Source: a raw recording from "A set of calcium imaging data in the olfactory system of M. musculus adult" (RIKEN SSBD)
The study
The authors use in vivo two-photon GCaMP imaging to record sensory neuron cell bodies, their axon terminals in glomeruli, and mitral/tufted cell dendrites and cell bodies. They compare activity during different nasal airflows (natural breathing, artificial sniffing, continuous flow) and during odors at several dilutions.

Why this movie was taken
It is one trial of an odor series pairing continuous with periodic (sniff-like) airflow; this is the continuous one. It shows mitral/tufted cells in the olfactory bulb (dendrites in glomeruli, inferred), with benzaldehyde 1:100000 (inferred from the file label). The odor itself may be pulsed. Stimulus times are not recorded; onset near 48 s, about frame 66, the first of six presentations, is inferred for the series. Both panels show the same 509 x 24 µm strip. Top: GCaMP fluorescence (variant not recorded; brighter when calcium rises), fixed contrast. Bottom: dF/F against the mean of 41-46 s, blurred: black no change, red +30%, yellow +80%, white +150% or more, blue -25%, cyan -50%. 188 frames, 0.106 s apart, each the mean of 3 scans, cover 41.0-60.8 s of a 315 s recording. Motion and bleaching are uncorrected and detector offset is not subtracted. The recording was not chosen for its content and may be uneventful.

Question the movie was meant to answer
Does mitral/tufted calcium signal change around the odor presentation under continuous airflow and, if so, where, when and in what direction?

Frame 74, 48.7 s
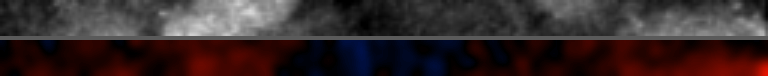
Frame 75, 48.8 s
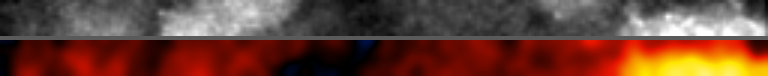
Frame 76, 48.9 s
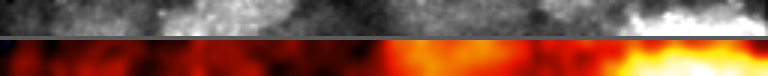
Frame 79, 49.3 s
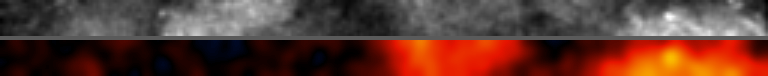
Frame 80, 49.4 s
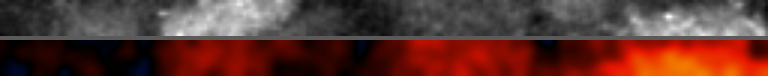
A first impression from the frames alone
Two bursts about 0.5-0.6 s apart under nominally continuous airflow. Seen: the right-hand tufts rise to about 93-96% above baseline at 48.9-49.1 s, fall to about 36%, climb again to about 87% at 49.6 s, then stop, with no third large burst through 60.8 s. Known: nasal airflow normally sets the bulb's slow rhythm, and external tufted cells and glomerular circuits can burst on their own. Inference: the packeting may come from the glomerular network once odor drives it, from residual nasal pressure or odor pulsing, or from a short odor pulse with a valve transient. A network source would be notable because steady flow is meant to remove the sniff rhythm.

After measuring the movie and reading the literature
Several odor-bulb patches fire twice to one odor
In one odor presentation to a mouse whose nasal airflow was labeled steady, all five measured patches of the smell center brightened twice within about 1.3 seconds, at least three of them clearly on their own account; the cause, whether two pulses of odor or air or a rhythm made by the brain, is untested.

No pressure, odor, valve or breathing trace, blank-air trial or later presentation is available, so the cause of this doublet cannot be tested. What can be checked is the signal.

The flagged region does fire twice: peaks at 49.01 and 49.60 s, more than halved between, no third burst. The second rise is 17-21 baseline SD.

It is not alone. Two bursts appear in 5 of 5 measured regions, in one presentation of one movie. Three are clearly separable, B, C and E. D, next to C and E, is 91% predictable from them and may be stray light; A's second burst is small and its timing poorly fixed. B's second burst precedes E's by 0.19 s, so light from E cannot explain it.

The intervals are informative and cut against a simple account: 0.52 s in B, 0.59 in E, 0.75 in C, the last two different beyond noise. In the companion movie, where a sniff pump supplies a known common drive, four regions agree at 0.56-0.59 s.

Still, I lean to an outside cause, about 45%: two pulses of odor or flow, with glomerulus-specific delays. B is the main reason. Under sniffing it swings 28% per sniff and odor barely raises its peaks; under continuous flow it is nearly flat, then fires two sniff-sized bursts at odor time. But B may be odor sensitive and at a ceiling, and its match to the periodic odor residual is poor (r 0.69). Sniff-subtracted shapes match in C, D and E (r 0.95-0.97), although C's second burst has no clear counterpart.

A bulb rhythm set off by odor is the main rival, about 30%, favored by the unequal intervals. Residual breathing, about 10%, would need B to oscillate beforehand; baseline 1.67-Hz amplitude is at most 2.8%, against 9-28% under sniffing, though a few regions rank high against chance. Sensory adaptation or OFF responses are about 10%.

Could processing have made it? Averaging three scans gives 0.106 s per frame, about five to six frames per interval, which blurs but should not create the dip (inference). The strip samples only 24 µm of each glomerulus. Display clipping hides peak height. Excerpting is the serious limit: one of six presentations.

The nearest paper opened found no slow rhythm in rat bulb under continuous clean air (PMC3027679). What is left as new is one example, in several glomeruli, of a two-burst odor response under flow labeled continuous. The probable source paper could not be read, so it may already plot this.

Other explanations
1. Network rhythm or rebound set off by odor onset, loosely coordinated across glomeruli: about 30%. For: unequal intervals and growing spread; no clear pump rhythm in baseline; undershoot afterwards; one weak spontaneous pair in D at 44.39 and 44.92 s. Against: similar window in all regions, no third cycle, B fires although its periodic odor response is small. Test needed: steady measured flow with a square odor pulse.

2. Residual breathing or nasal pressure sampling a short odor pulse: about 10%. For: plausible interval. Against: baseline regions are uncorrelated (-0.17 to 0.38, against 0.38-0.91 under periodic flow), and B is nearly flat. Not excluded: small amplitudes at 1.67 Hz rank at the 0.89-0.98 level of the broad null in B, C (before odor) and D, and C before and D after odor at 0.97 of a local null.

3. Sensory-neuron adaptation or odor ON/OFF responses: about 10%. OFF responses were 2% of glomerular regions in PMC3578271; that was a different preparation.

4. Mixed or other biological cause: about 4%.

5. Motion, splice, display or averaging artefact making the E doublet: about 1%. Stray light making some of the extra regions, D most of all: quite possible.

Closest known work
Nearest paper opened: PMC3027679 (passages). In anesthetized rats continuous deodorized nasal flow never gave a slow bulb rhythm (27 trials, 3 rats, their Fig S2). Same: little or no sniff rhythm in our continuous baseline. Differs: rat field potentials, no odor in that test. Left as new: a single example of a two-burst odor response in several mouse glomeruli under flow labeled continuous.

PMC3432043 (passages): cites earlier work that slow patterning was absent with continuous odor stimulation; freely breathing rats.
PMC13330860 (passages): sniff initiation aligns theta in the human bulb; related idea, but a sniff is present.
PMC3578271 (passages): ON and OFF odor responses in mouse.
PMC8059884 (passages): glomerulus-specific slow input dynamics, which could give unequal second bursts.
PMC7378796 (passages): sniff-locked input and output signals in mouse.
PMC6597857 (opened, term search): inhalation-linked dynamics; nothing found on continuous flow.

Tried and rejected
Confinement to the right-hand glomerulus: rejected, since B and C also burst twice and at other times. Field-wide independence of all five: not kept, since D is 91% predictable from C and E. Motion or repeated frames as cause: rejected. Sniff pump left running at full strength: rejected; the same fit finds 9-28% in all periodic regions and 0.5-2.8% in continuous ones; a weak residual is not excluded. A single shared pulse pair with identical timing: disfavored by C against E.

